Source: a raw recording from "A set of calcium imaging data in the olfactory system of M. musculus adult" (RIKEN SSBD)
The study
In vivo two-photon GCaMP imaging of sensory neurons, their axon terminals in glomeruli, and mitral/tufted cells, comparing activity under different nasal airflows and during odors at several dilutions.

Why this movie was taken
It is one of many trials, in a series pairing odor mixtures with continuous or periodic airflow. Filmed: olfactory bulb of a living mouse, mitral/tufted cells (dendrites in glomeruli, inferred). GCaMP variant and genotype are not recorded. Odor: valeraldehyde + amyl acetate 1:100000 (inferred from the file label; proportions unknown). Airflow is continuous instead of sniff pulses (inferred); the odor itself may be pulsed. Both panels show the same 509 x 24 µm strip, 0.66 µm per displayed pixel. Top: gray fluorescence, fixed contrast, lightly smoothed. Bottom: dF/F against the mean of 41-46 s (4 µm blur): black no change, red +30%, yellow +80%, white +150% or more, blue -25%, cyan -50%. 188 frames, 0.106 s apart, each the mean of 3 scans, cover 41.0-60.8 s of a 315 s recording. Stimulus times are not recorded; first odor onset, about 48 s, is inferred from other sampled trials. Motion, bleaching and detector offset are uncorrected, so drift or focus shifts can mimic signal changes. The trial was not chosen for its content and may be uneventful.

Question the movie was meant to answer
Does fluorescence along the strip change around the inferred odor time under continuous airflow, and if so where, when and in which direction?

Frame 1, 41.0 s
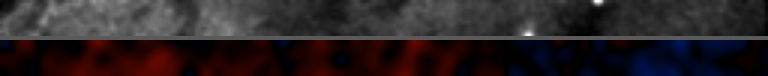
The strip crosses the input layer of a living mouse's olfactory bulb, where mitral and tufted cells (inferred here) spread dendritic tufts inside glomeruli. Each glomerulus collects axons from sensory neurons that share one odorant receptor. Their glutamate depolarizes the tufts, calcium enters and GCaMP brightens, while periglomerular and granule cells inhibit the same mitral and tufted cells, so an odor can raise or lower their calcium. Sniffing normally delivers this input in bursts, partly because many sensory neurons also respond to airflow pressure. Continuous airflow probably removes that rhythm, so the trial asks how the network handles an aldehyde-ester mixture without it.

No odor is expected yet, and the cells appear to be at rest with small fluctuations. GCaMP-bearing neuropil is brightest toward one end, probably one or more glomeruli, and is broken by darker gaps that could be vessels or unlabelled tissue. Two compact bright spots near the darkest gap may be small cell bodies, processes or autofluorescent deposits. The brighter half sits only about 3-6% above its baseline mean (small patches reach 13%) and the dimmer end about 3% below. Because this frame belongs to that baseline, so small a split could be spontaneous activity, or a slight tilt or focus drift.

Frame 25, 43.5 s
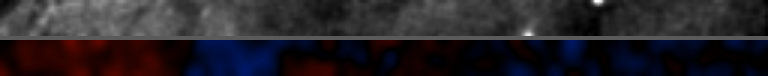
The mitral and tufted tufts are probably fluctuating spontaneously, with neighbouring glomeruli rising and falling independently; nothing here looks like an odor response. Beyond the darkest gap, the dim neuropil brightens together by about 10% at 41.7 s and is back at baseline within 0.3 s, with weaker rises near 42.3 and 42.6 s. The bright end instead sinks about 5% below baseline by 41.8 s, stays mostly low through 43.1 s and rises to about 6% by 43.5 s, while the adjoining patch across a narrow dark gap falls by a similar amount.

These domains are roughly 50-100 µm wide, like mouse glomeruli, whose median effective diameter is about 78 µm (PMC12686850), and several borders follow the dark gaps. The two halves of a domain fluctuate together while separate domains hardly correlate, which is hard to get from detector noise. Tufts sharing a glomerulus receive common input and are electrically and synaptically coupled in other studies, which could explain such patchwise activity. Residual airflow-driven input or local inhibition could also contribute.

No shared 0.6 s rhythm appears, whereas in periodic-airflow trials of this strip all domains swing together at that pace. The opposing reversals, with nearly stationary spots, weaken the earlier idea of steady tilt or focus drift, though brief motion remains possible.

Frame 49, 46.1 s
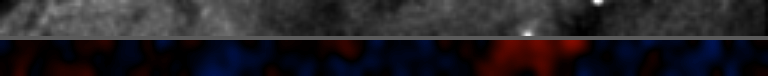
The tufts of one probable glomerulus, on the near side of the darkest gap, appear to produce brief spontaneous calcium rises. This domain, about 70 µm wide, goes from 3-7% below baseline at 45.7-45.8 s to about 9% above it at 46.0 s and 7% at 46.1 s, with patches near 15-19%. A rise of almost the same size filled much the same territory at 44.4-44.6 s, and another flashed at 45.4-45.5 s, so these tufts are probably activated together repeatedly. Elsewhere, external tufted cells burst intrinsically and help synchronize their glomerulus, a plausible driver here; residual airflow input is another.

The neuropil beyond the gap keeps its own timing: it rises about 9% at 45.0 s, when the near side is quiet, and falls below baseline as the near side flashes at 45.4 s. The bright end's earlier rise is gone by 44.0 s, with only patchy elevations afterwards. The domain's restriction and the stationary compact spots argue against a shift of the whole strip, although local focus change remains possible. Three small rises do not establish a rhythm, and all precede the inferred odor onset.

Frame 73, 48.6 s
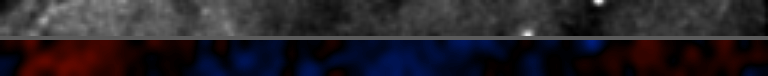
The tufts keep activating one glomerulus-sized territory at a time, and no clear odor response has emerged by about half a second after the inferred onset. In the domain beside the darkest gap, calcium is already back below baseline by 46.3 s, so its rise lasted only about 0.2 s; the same tufts rise again by 5-6% at 46.5-46.6 s and are quiet by 46.9 s, as repeated short bursts would look. Neuropil beyond the gap then rises about 6% at 47.3 s and is below baseline by 47.6 s. The middle domain, about 100 µm wide, rises only about 4% at 48.2 s and is 4% below baseline at 48.6 s.

The bright end, after dipping about 5% at 46.9 s, hovers slightly above baseline from 47.4 s and reaches about 5% at 48.6 s, with patches near 10%. This could be the first odor-driven input to its glomerulus, with inhibition lowering the middle domain, but both changes match earlier spontaneous ones in size. A rise that persists or grows would favour odor; a quick collapse would favour ongoing activity.

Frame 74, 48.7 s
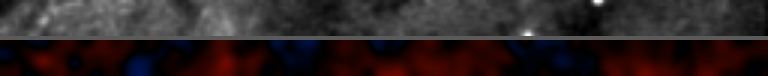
The bright end's possible odor response does not hold. Its calcium slips from about 5% to 2% above baseline within a single frame (0.1 s), with patches scattered on both sides of zero. The adjoining patch and the middle domain do the reverse, going from 3-4% below baseline to about 5-6% above it, and the neuropil beyond the darkest gap edges up from 3% to 5%.

A fall of about 3% needs no special explanation: calcium clearance and GCaMP unbinding can dim a weak signal that much in one frame, and ordinary fluctuation is as large. The joint lift of three territories is more interesting, because until now they have mostly risen separately. For each one it is only about one to two times the usual flicker, so a single frame cannot separate the start of a response from coincidence.

The nearly stationary compact spots argue against a sideways shift, though brief movement in depth remains possible. An odor response would need to persist over several frames in one territory.

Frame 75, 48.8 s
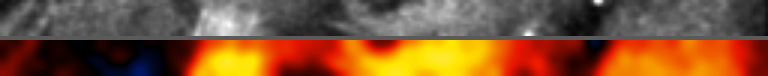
The mitral and tufted tufts of at least three separate glomerulus-sized territories load calcium almost together, in what is probably the first odor response. Within about 0.1 s, the adjoining patch and the middle domain go from about 5% to nearly 70% above baseline (80-90% in their cores), and the neuropil beyond the darkest gap reaches about 50%. That is many times the earlier flicker. The bright end stays near baseline, so the recruitment is selective, although a narrow strip of tissue beyond it lifts by about 10%.

An odor front carried by steady airflow would reach many sensory neurons nearly at once, and a two-component mixture can engage several receptor types, hence several glomeruli. A frame this fast blurs any order among them. The weaker rise of about 25% between territories and on the darkest gap's near side could be out-of-focus tufts or dendrites.

The stationary compact spots, quiet gap and spared bright end argue against movement, though persistence is still needed. The small joint elevations at 48.7 s in these same territories may have been the onset, not just flicker.

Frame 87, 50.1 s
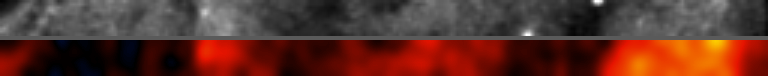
The tufts sustain their response for about a second, meeting the persistence test and making an odor response much more likely than flicker. All three recruited territories reach roughly 110-125% above baseline by 49.0 s, ease to about 65-80% at 49.4 s, then rise together again to 105-115% at 49.7 s. A second continuous-airflow trial of this strip shows similar twin peaks, so the rebound is not chance. Its 0.6 s spacing equals the sniff period of the periodic trials, but no such rhythm preceded the odor; pulsed odor arrival or network feedback are therefore at least as likely as breathing.

The bright end also responds weakly: it arrives about 0.2 s later and stays 9-16% up from 49.0 to 49.8 s, beyond its earlier flicker in size and persistence. Tissue at its far edge gains about 20%. Their flatter course is not simply light spread from the strong domains.

By 50.1 s the adjoining patch and middle domain have fallen to about 20%, while neuropil beyond the darkest gap keeps about 45%. That domain also lagged slightly at 48.8 s, so its receptors may follow the mixture more slowly, or inhibition may cut the others short. Odor offset or adaptation could drive the decline.

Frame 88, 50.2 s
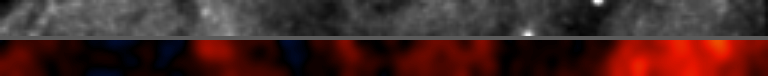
The odor-recruited tufts go on losing calcium together, as expected if their excitatory drive has weakened and the calcium already inside is being pumped out. Neuropil beyond the darkest gap falls from about 45% to 26% above baseline. The adjoining patch drops from roughly 22% to 11%, and the middle domain from about 18% to 9%. These last two steps are about as large as the strongest earlier fluctuations, but they continue a decline already under way.

Because each territory loses about half its signal, one shared cause, such as fading input or network-wide inhibition, could explain this interval. The slower domain is still the most active, but its lead now looks more like a delayed fall than a separate sustained response. Small dips below baseline in parts of the bright end and between the first two territories are too weak to show inhibition. Odor offset, adaptation and a trough before another rise all remain possible.

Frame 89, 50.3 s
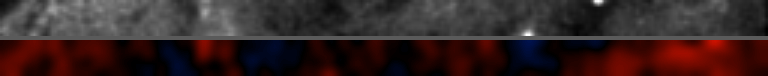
The odor-recruited tufts are nearly back to rest, and the domain that stayed active longest is now catching up with the others. Neuropil beyond the darkest gap halves again, from about 26% to 13% above baseline, while the adjoining patch averages only about 3%, with one narrow elevation near 10-15%, and the middle domain is patchy at about 4%. Losing a similar fraction in successive frames is what calcium clearance and GCaMP unbinding would give once excitatory drive has largely stopped, supporting a delayed fall over a separate sustained response.

The fall is uneven within that last domain: its side nearer the gap is at about 10% and its far side at about 15%, perhaps because different tufts, or even two glomeruli, share it. Shallow dips below baseline beside the gap and between the first two territories, like the bright end's slight rise, remain within earlier flicker, so inhibition is not demonstrated. Whether the odor ended or the network adapted is still unresolved.

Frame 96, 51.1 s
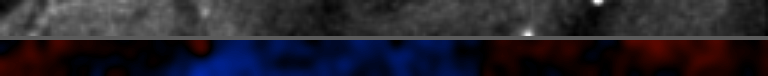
The tufts of two odor-recruited territories now fall below their resting calcium and stay there, so the response is probably followed by suppression. From 50.7 s, the adjoining patch and middle domain sit about 4-9% below baseline, with the neuropil between them 2-5% low, across some 200 µm. Each frame's dip is flicker-sized, but half a second of persistence is not. The middle domain's side nearest the darkest gap is back at baseline by 51.1 s.

Lingering periglomerular or granule-cell inhibition, afterhyperpolarization or weaker sensory transmitter release could cut the tonic activity included in the baseline. The low zone coincides with two territories that had just been active, while the bright end stays slightly raised and the spots hold still; a uniform shift would not pick those out, though local focus change remains possible.

Neuropil beyond the gap stops halving: it touches about 7% at 50.4 s, rises again to about 17% at 50.6 s, then eases to 5%. A delayed fall alone was therefore too simple; weak residual drive probably reached these tufts once more.

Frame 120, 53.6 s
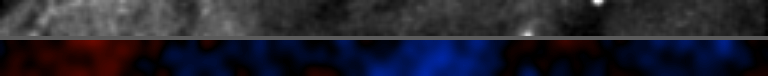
The middle domain's tufts stay below resting calcium for nearly 3 s without a break, making post-odor suppression there more convincing. Their dip eases to about 3% at 51.5 s, deepens to about 9% from 51.9 to 52.3 s, eases to 2% near 53.0 s and is back at 8% by 53.6 s. GCaMP decay from the response would leave fluorescence above baseline, so probably tonic firing or transmitter release has dropped, through lasting periglomerular or granule-cell inhibition or depressed sensory terminals. In other work, odor-suppressed mitral and tufted calcium nearly always came with reduced glutamate input (PMC8059884), which makes weaker input a serious candidate. A brief afterhyperpolarization alone now seems less likely.

The adjoining patch touches baseline at 51.7 and 52.8 s but averages about 5% low, so its suppression is slightly weaker. Neuropil beyond the darkest gap loses its residual elevation by 51.2 s, gives one brief 12% rise at 52.4 s, probably spontaneous, and otherwise drifts to about 4% low. The bright end swings both ways around baseline, which argues against uniform bleaching, though local focus drift could deepen the middle dip. No second odor response appears, but offset and adaptation remain indistinguishable.

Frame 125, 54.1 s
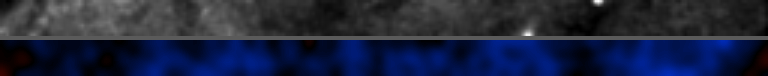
The low-calcium state briefly extends over almost the whole strip, on top of the steadier deficit in the recruited territories. Neuropil beyond the darkest gap deepens from about 4% low at 53.7 s to 10% below baseline. Tufts on the gap's near side flicker up by 3% at 53.8 s, then fall to about 9% below by 54.1 s. The adjoining patch and middle domain hold at about 5-9% low throughout, while the bright end, near baseline until then, dips about 4% in the last frame only.

The dips at the bright end and the near side are within their ordinary swings, so this single strip-wide frame may be independent fluctuations that happen to coincide; wide-reaching granule or short-axon-cell inhibition or a lull in airflow-driven input are other possibilities. Unlike these brief dips, the deficit in the adjoining patch and middle domain stays within the borders of the odor-excited zones, which favours a local consequence of their activity. Blood-volume increases, which absorb light, could also follow active glomeruli, and focus drift is not excluded.

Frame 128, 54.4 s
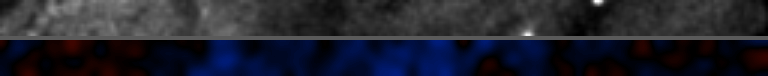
The shared low-calcium state breaks up within 0.3 s, leaving the two territories that had already been low. Neuropil beyond the darkest gap recovers from about 10% below baseline to level with it, and tufts on the gap's near side return from 9% to about 3% below. The bright end, down only in the previous frame, is 3-4% above baseline at 54.2-54.3 s and near it by 54.4 s, no more than its ordinary flicker. The adjoining patch and middle domain ease from about 9-10% to 6% low and do not reach rest.

Such quick, unequal recoveries suit separate dips ending in different groups of tufts, as local inhibition lifts or spontaneous input resumes. Blood-volume changes usually take longer to reverse, and uniform focus drift would not leave the middle behind, although uneven tissue movement could. The strip-wide low at 54.1 s was therefore probably a brief overlap, with the longer suppression of the middle domain and adjoining patch again standing apart. Each step is still flicker-sized, and no new odor response appears.

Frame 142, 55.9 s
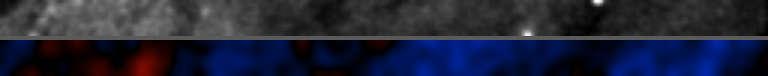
The recruited tufts have not returned to rest; they stay about 6% below resting calcium on average some five seconds after their response faded, with brief easing. The middle domain comes within 2-3% of baseline at 55.0-55.2 s but is again about 10% low in its centre and gap side by 55.9 s. Neuropil beyond the gap dips to 9-10% low near 55.0 s, recovers to slightly above baseline at 55.3 s, then falls again, so the recovery at 54.4 s did not hold. The bright end instead rises about 10% at 55.5 s, its largest swing since the odor response, and ends near baseline with one patch at about 15%.

Almost the whole strip is low in single frames at 54.7 and 55.2 s, so a weak shared component, from breathing-related input or tissue movement, could ride on these fluctuations. The slower deficit keeps to the odor-recruited territories, which suits reduced tonic drive or lasting inhibition better than focus drift; local blood-volume absorption is harder to exclude. The bright end's rise argues against uniform bleaching. No second odor response appears.

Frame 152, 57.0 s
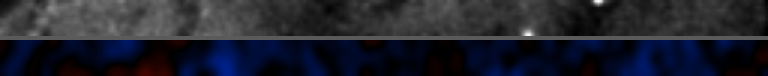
The recruited tufts still spend most of their time below resting calcium, and the deficit is now deepest in the adjoining patch, which stays about 5-11% low throughout. Its suppression, slightly the weaker earlier, is now at least equal to the middle domain's. The middle domain is 4-9% low until 56.9 s, then comes within 2% of baseline at 57.0 s. A single frame cannot establish recovery, and the step is flicker-sized. Neuropil beyond the darkest gap stays about 4-7% low in every frame.

Tufts on the gap's near side return to about baseline at 56.1 s and again from 56.5 to 56.7 s while both neighbouring territories are low, which argues against uniform bleaching or widespread blood-volume absorption. The bright end loses its raised patch, dips about 7% in a single frame at 56.7 s and recovers at once, as in its earlier swings.

Reduced tonic activity, through lingering local inhibition or weaker sensory release, could explain a deficit confined to the odor-excited territories, though uneven focus drift remains possible. No second odor response appears.

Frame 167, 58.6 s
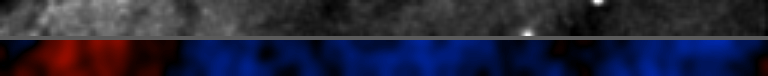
The recruited tufts remain mostly below resting calcium more than nine seconds after the response began, while the bright end, only weakly excited by it, starts to rise. The middle domain's approach to baseline at 57.0 s does not hold: it is about 8% low at 57.3-57.4 s, touches or slightly exceeds baseline at 58.0-58.2 s, then sinks to 8-9% low. The adjoining patch stays 3-9% low, and neuropil beyond the darkest gap fluctuates between baseline and 10% low. Tufts on the gap's near side are raised by only about 3% from 57.5 to 57.7 s, no more than flicker.

The bright end goes from about 3% below baseline at 58.0 s to near baseline at 58.5 s, then jumps to about 9% above within one frame, with cores near 15%. The middle is low at that moment, but it was already equally low in the two preceding frames, and the two domains show no consistent opposition over the trial so far. Inhibition between glomeruli or tissue tilt is therefore not needed to link them. A spontaneous input burst is a simpler guess; the rise must persist before it counts as a response, and the original territories show no second odor response.

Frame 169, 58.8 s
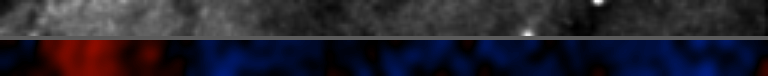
The tufts at the bright end hold their calcium rise for two more frames: it peaks at about 13% across the territory at 58.7 s, with a core near 20%, and then draws back to about 9%. The core is some 60 µm wide, the scale of one glomerulus, so this is more than a single-frame flicker. It is far below the odor response of the strongly recruited territories, and spontaneous glomerular input could explain it as well as a late or weak odor effect.

Meanwhile the middle domain stays about 8% low at 58.7 s, as the bright end peaks, and eases to about 3% low at 58.8 s as the bright end declines. The adjoining patch stays 6-8% low and neuropil beyond the darkest gap 6-7% low. The bright end's rise thus leaves its neighbours much as they were, which weakens both simple tilt and strong mutual inhibition. The middle domain's partial lift is flicker-sized, as were earlier recoveries that failed.

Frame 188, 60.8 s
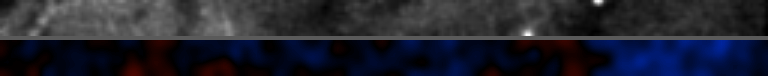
The tufts at the bright end let their late calcium rise fade over less than a second, from about 9% above baseline at 59.0 s to 6% at 59.1 s, a few percent at 59.3-59.4 s and baseline by 59.6 s. This uneven but graded decline resembles calcium clearance after a spontaneous burst more than abrupt movement. The middle domain deepens to about 10% low at 59.7-59.8 s, after the bright end has faded, so sustained opposition between them is unlikely.

The recruited tufts stay below resting calcium until the final frames, when the middle domain is about 3% low and the adjoining patch nears baseline, exceeding it in places. Neuropil beyond the darkest gap is instead about 9% low. One frame cannot establish recovery.

The clear event remains the selective, three-territory rise at 48.8 s, near the inferred odor onset, largely over within two seconds. The lower state afterwards lasted about ten seconds and mirrored the response pattern along the strip: deepest in the adjoining patch and middle domain, slower in the neuropil beyond the gap, absent on average at the bright end. That favours reduced tonic drive or inhibition in the excited glomeruli over a general focus drift, though local blood-volume change is not excluded. No second odor response appears.

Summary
In the olfactory bulb, sensory axons sharing one receptor excite mitral and tufted tufts (inferred here) within a glomerulus, and local interneurons restrain them. GCaMP reports the resulting calcium. From 41.0 to 48.7 s, glomerulus-sized territories fluctuated by about 5-11%, mostly for 0.1-0.3 s. Each moved as a unit but largely independently of its neighbours, as spontaneous glomerular activity would; slight movement may add to it.

At 48.8 s, three territories (the patch adjoining the bright end, the middle domain and the neuropil beyond the darkest gap) rose nearly together. They reached roughly 110-125% above baseline by 49.0 s, eased to 65-80%, rebounded at 49.7 s and were largely back by 50.3 s. The bright end joined later and weakly, at 9-16%. Sensory input from the odor mixture probably drove this selective recruitment.

From 50.7 s, the adjoining patch and middle domain averaged about 6% below baseline, with brief recoveries. The neuropil beyond the gap gave a small further rise at 50.6 s, joined the deficit by about 53 s and was still low at 60.8 s. The bright end made a separate rise of about 13% around 58.6-59.0 s, gone by 59.6 s.

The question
Yes, for a change near the inferred odor time. Fluorescence clearly increases in three territories, starting between 48.7 and 48.8 s, about 0.8 s after the inferred odor onset, and stays high for about a second. The frames from 48.8 to 50.1 s show this; 48.7 s shows the flicker-sized state just before. Size, persistence, selectivity and stationary bright spots favour neural activity over movement. A weaker decrease follows, seen at 51.1 and 55.9 s. It mirrors the response along the strip and recurs in a second continuous-airflow trial, so general focus drift is an unlikely cause; local blood-volume change could contribute.

The movie alone cannot prove that odor caused the rise, because stimulus times are unrecorded, though three sister trials respond in the same territories at 48.5-49.0 s. Compared with the two periodic-airflow trials, continuous airflow removes the shared 0.6 s baseline rhythm but leaves an odor response of similar size. An odor-free control is still missing.

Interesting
1. The recruited territories peaked twice together, 0.6 s apart. The second continuous-airflow trial also shows two peaks, 0.5-0.6 s apart, and the periodic trials two peaks at about their sniff interval. Pulsed odor arrival, leftover flow modulation or network feedback could produce this; ordinary breathing rhythm is less likely, since no such rhythm precedes the odor. The peaks are certain, their cause a guess. Recording odor concentration and nasal pressure at the nose would separate these.

2. The adjoining patch and middle domain stayed low for nearly ten seconds. Lasting inhibition or reduced sensory release could lower tonic activity; elsewhere, suppressed mitral and tufted calcium usually accompanies reduced glutamate input (PMC8059884). I am confident in the deficit and moderately so in a neural origin. A calcium-insensitive second fluorophore would test for drift and blood absorption; blocking GABA receptors locally, or imaging sensory terminals, would separate the neural causes.

3. The bright end responded late and weakly, then rose alone for about a second near 58.6 s. The late rise is probably a spontaneous glomerular burst, as rises of about 10% also occur there at other times in the second continuous-airflow trial, but a late odor effect or slight movement in depth is possible. Odor-free trials and repeats with axial motion tracking would show whether it follows odor.

